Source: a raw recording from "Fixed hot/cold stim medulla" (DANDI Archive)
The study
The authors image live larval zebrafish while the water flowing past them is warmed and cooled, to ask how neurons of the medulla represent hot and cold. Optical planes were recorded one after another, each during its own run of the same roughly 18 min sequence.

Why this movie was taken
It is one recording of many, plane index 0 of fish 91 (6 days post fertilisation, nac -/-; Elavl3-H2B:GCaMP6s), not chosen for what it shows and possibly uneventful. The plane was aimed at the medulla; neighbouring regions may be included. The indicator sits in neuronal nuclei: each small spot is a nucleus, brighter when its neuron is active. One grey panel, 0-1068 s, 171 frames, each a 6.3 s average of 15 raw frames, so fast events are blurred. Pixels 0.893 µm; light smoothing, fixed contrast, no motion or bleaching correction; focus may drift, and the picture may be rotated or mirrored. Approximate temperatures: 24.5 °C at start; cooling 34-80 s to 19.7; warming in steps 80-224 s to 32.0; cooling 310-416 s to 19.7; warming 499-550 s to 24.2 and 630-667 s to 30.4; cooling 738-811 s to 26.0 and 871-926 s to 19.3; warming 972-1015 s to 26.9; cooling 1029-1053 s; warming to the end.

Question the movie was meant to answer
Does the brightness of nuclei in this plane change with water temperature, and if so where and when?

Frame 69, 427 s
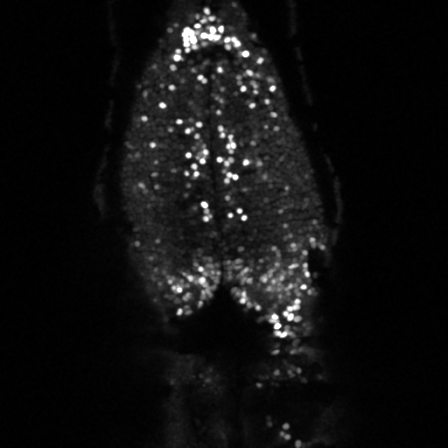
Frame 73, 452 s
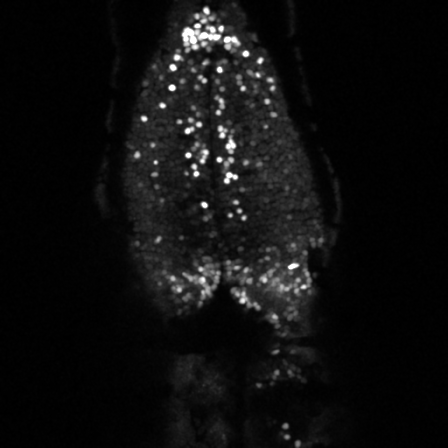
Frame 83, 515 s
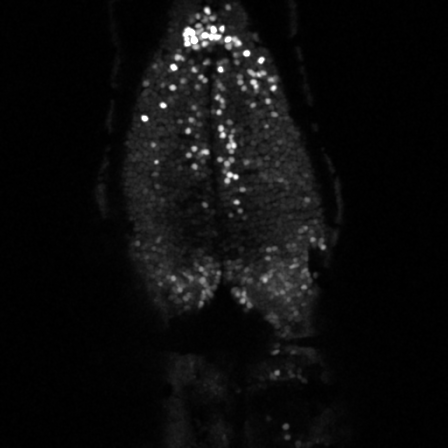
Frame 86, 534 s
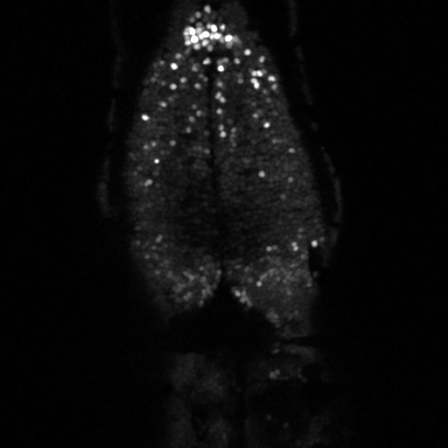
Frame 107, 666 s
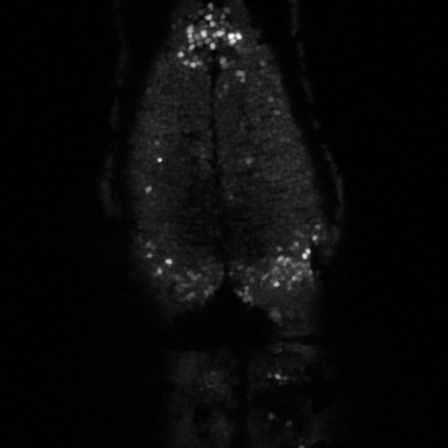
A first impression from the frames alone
A compact rostral group gives a short, repeatable burst near 20 °C that is absent on the first cooling. Seen: a tight clump goes from dim to among the brightest cells in the plane within one or two averaged frames as the water nears 19.5-20 °C in the second and third coolings, then fades together within about 30 s while paramedian cells stay on. At 88 s, after the first cooling reached about 19.7 °C, the clump is essentially absent. Inference: it may report crossing into strong cold, need a longer time in the cold, or have become sensitised by the first exposure. If the band is cerebellum, neighbouring granule cells sharing an input would fit. Each burst also follows a movement by about 12 s, but so could have the first.

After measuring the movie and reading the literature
Cell cluster bursts in some coolings, not others
In one fish larva a small cluster of about six hindbrain cells fired together for about half a minute near 20 °C in two of three coolings, but in another recording at similar focus most of the same spots stayed quiet in the one cooling that could be compared, so it does not look like a fixed cold signal.

What could not be tested comes first: there is no movement record, no repeat at a fixed depth and no cell marker. Cause and cell type are therefore open.

As the water cools, many nuclei in this hindbrain plane brighten. One compact group at the rostral-lateral edge, possibly cerebellar by position, behaves differently. Its six core nuclei jump within one or two 6.3 s frames near 20 °C in the second and third of three coolings, stay above half height for about 31 s, and fall while the water is still cold. The core reaches 239 and 183, against 37 in the first cooling and a median of 25. The first reader saw this correctly.

Within this movie it is not gross defocus. The same dim nuclei are in place during the first cooling, and local structure matches post-burst frames at 0.86-0.87. Averaging cannot produce a burst lasting several frames in some nuclei only, although clipping hides true peak size. Two left-side nuclei fire at the same frames, one of which was moderately active in the first cooling too. The order of recruitment differs between bursts, and one core nucleus joins only weakly the second time.

The proposed cold codes are not supported by the one fair repeat. In plane 1 of the same fish the third cooling reached 18.7 °C, stayed cold and followed two earlier ramps. The clump area matched at 0.82-0.88 when the burst was due, yet four of five clump nuclei kept only 0.04-0.10 of their response, one kept 0.44, and 76 other active nuclei kept a median of 0.81. Three results weaken this. Ten of those 76 also kept under 0.15. The match later dips to 0.74-0.77. And in plane 1's first cooling one of six core positions did brighten, to about 135. A depth offset of microns or adaptation between runs could explain the difference.

Movement is a candidate only. Image jumps precede both bursts, but by chance two such coincidences have a probability near 10%; smaller shifts in the cold at frames 15-16 and 158, and a brief disturbance at frame 144 of plane 1, were followed by no burst.

The nearest paper opened reports a brain-wide calcium surge on cooling to 11 °C (PMC8996001), far colder and not local. No paper is linked to the record, and I found no report of this local burst. Two events in one fish, with one failed repeat, are an anecdote worth following with tail tracking and volume imaging.

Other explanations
(1) Fixed strong-cold threshold: for, onset near 20 °C twice; against, first cooling to 19.7 and plane 1's third to 18.7. About 0.08. (2) Sensitisation or longer dwell: for, first cooling was near 20 °C only for seconds; against, bursts began within about a frame of 20 °C, and plane 1's third cooling had both dwell and two prior ramps. About 0.1. Adaptation between runs is not excluded (run order inferred from plane index). (3) Movement while cold: for, jumps directly before 2 of 2 bursts; in plane 1's first cooling a jump at frames 13-15 coincides with a brief burst of neighbouring cells. Against: about 31% of frames follow a flagged frame by 1-2 (hand tally), so two by chance has a probability near 10%; cold-phase shifts at frames 15-16 and 158 of plane 0 had no burst, though they look like drift; plane 1 had a decorrelation at frame 144 with no clump burst; plane 1's second-cooling band activity had no jump. About 0.15. (4) Focus or display artefact: in plane 0 about 0.05; that a depth offset hides the clump in plane 1, about 0.2. (5) Cold calcium wave: local, recurring, no wave seen across the band. About 0.05. Rivals overlap with the best explanation, so figures do not sum to one.

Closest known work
Nearest: PMC8996001 (opened), cooling larval zebrafish to 11 °C gave a widespread calcium surge in pretectum and hindbrain. Same: cold-associated hindbrain calcium rise. Left as new: a local, roughly 30 s cluster burst near 20 °C in 2 of 3 coolings of one fish. PMC9519051 (opened): lateral-line and inner-ear input to eminentia granularis granule cells helps trigger arrest; same possible region, no temperature. PMC11255392 (opened): granule-cell clusters with tonic or graded luminance responses over seconds; visual and selected for reliability across repeats. PMC5701187 (not opened, abstract): heterogeneous granule-cell signals in optokinetic behaviour. PMC4584246 (not opened, abstract): state-dependent Purkinje bursting; other cell type and timescale.

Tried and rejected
Gross drift or defocus in the first cooling: rejected. Fixed response (same nuclei, drift-tolerant box and field-wide control in plane 1): not supported in the one matched cooling. Plane 1's second cooling is not usable (match to pre-burst images down to 0.57-0.59). Strictly one-sided: rejected, two left nuclei fire too. Identical repeats: rejected, order differs. Planes 5 and 6: deeper fields; plane 5's lateral cluster is active in all three coolings and is not the same cells. Fish 85 and 89: other fields, clump not identifiable. PROCESSING: 15-frame averaging hides fast events and order within 6.3 s and cannot create a multi-frame burst confined to nuclei; fixed contrast clips the peaks and may hide differences in size; the single optical section leaves small depth shifts open, which is the main weakness of the plane-1 comparison. An earlier draft called the burst all-or-none; withdrawn, one nucleus fired only partly in the third.

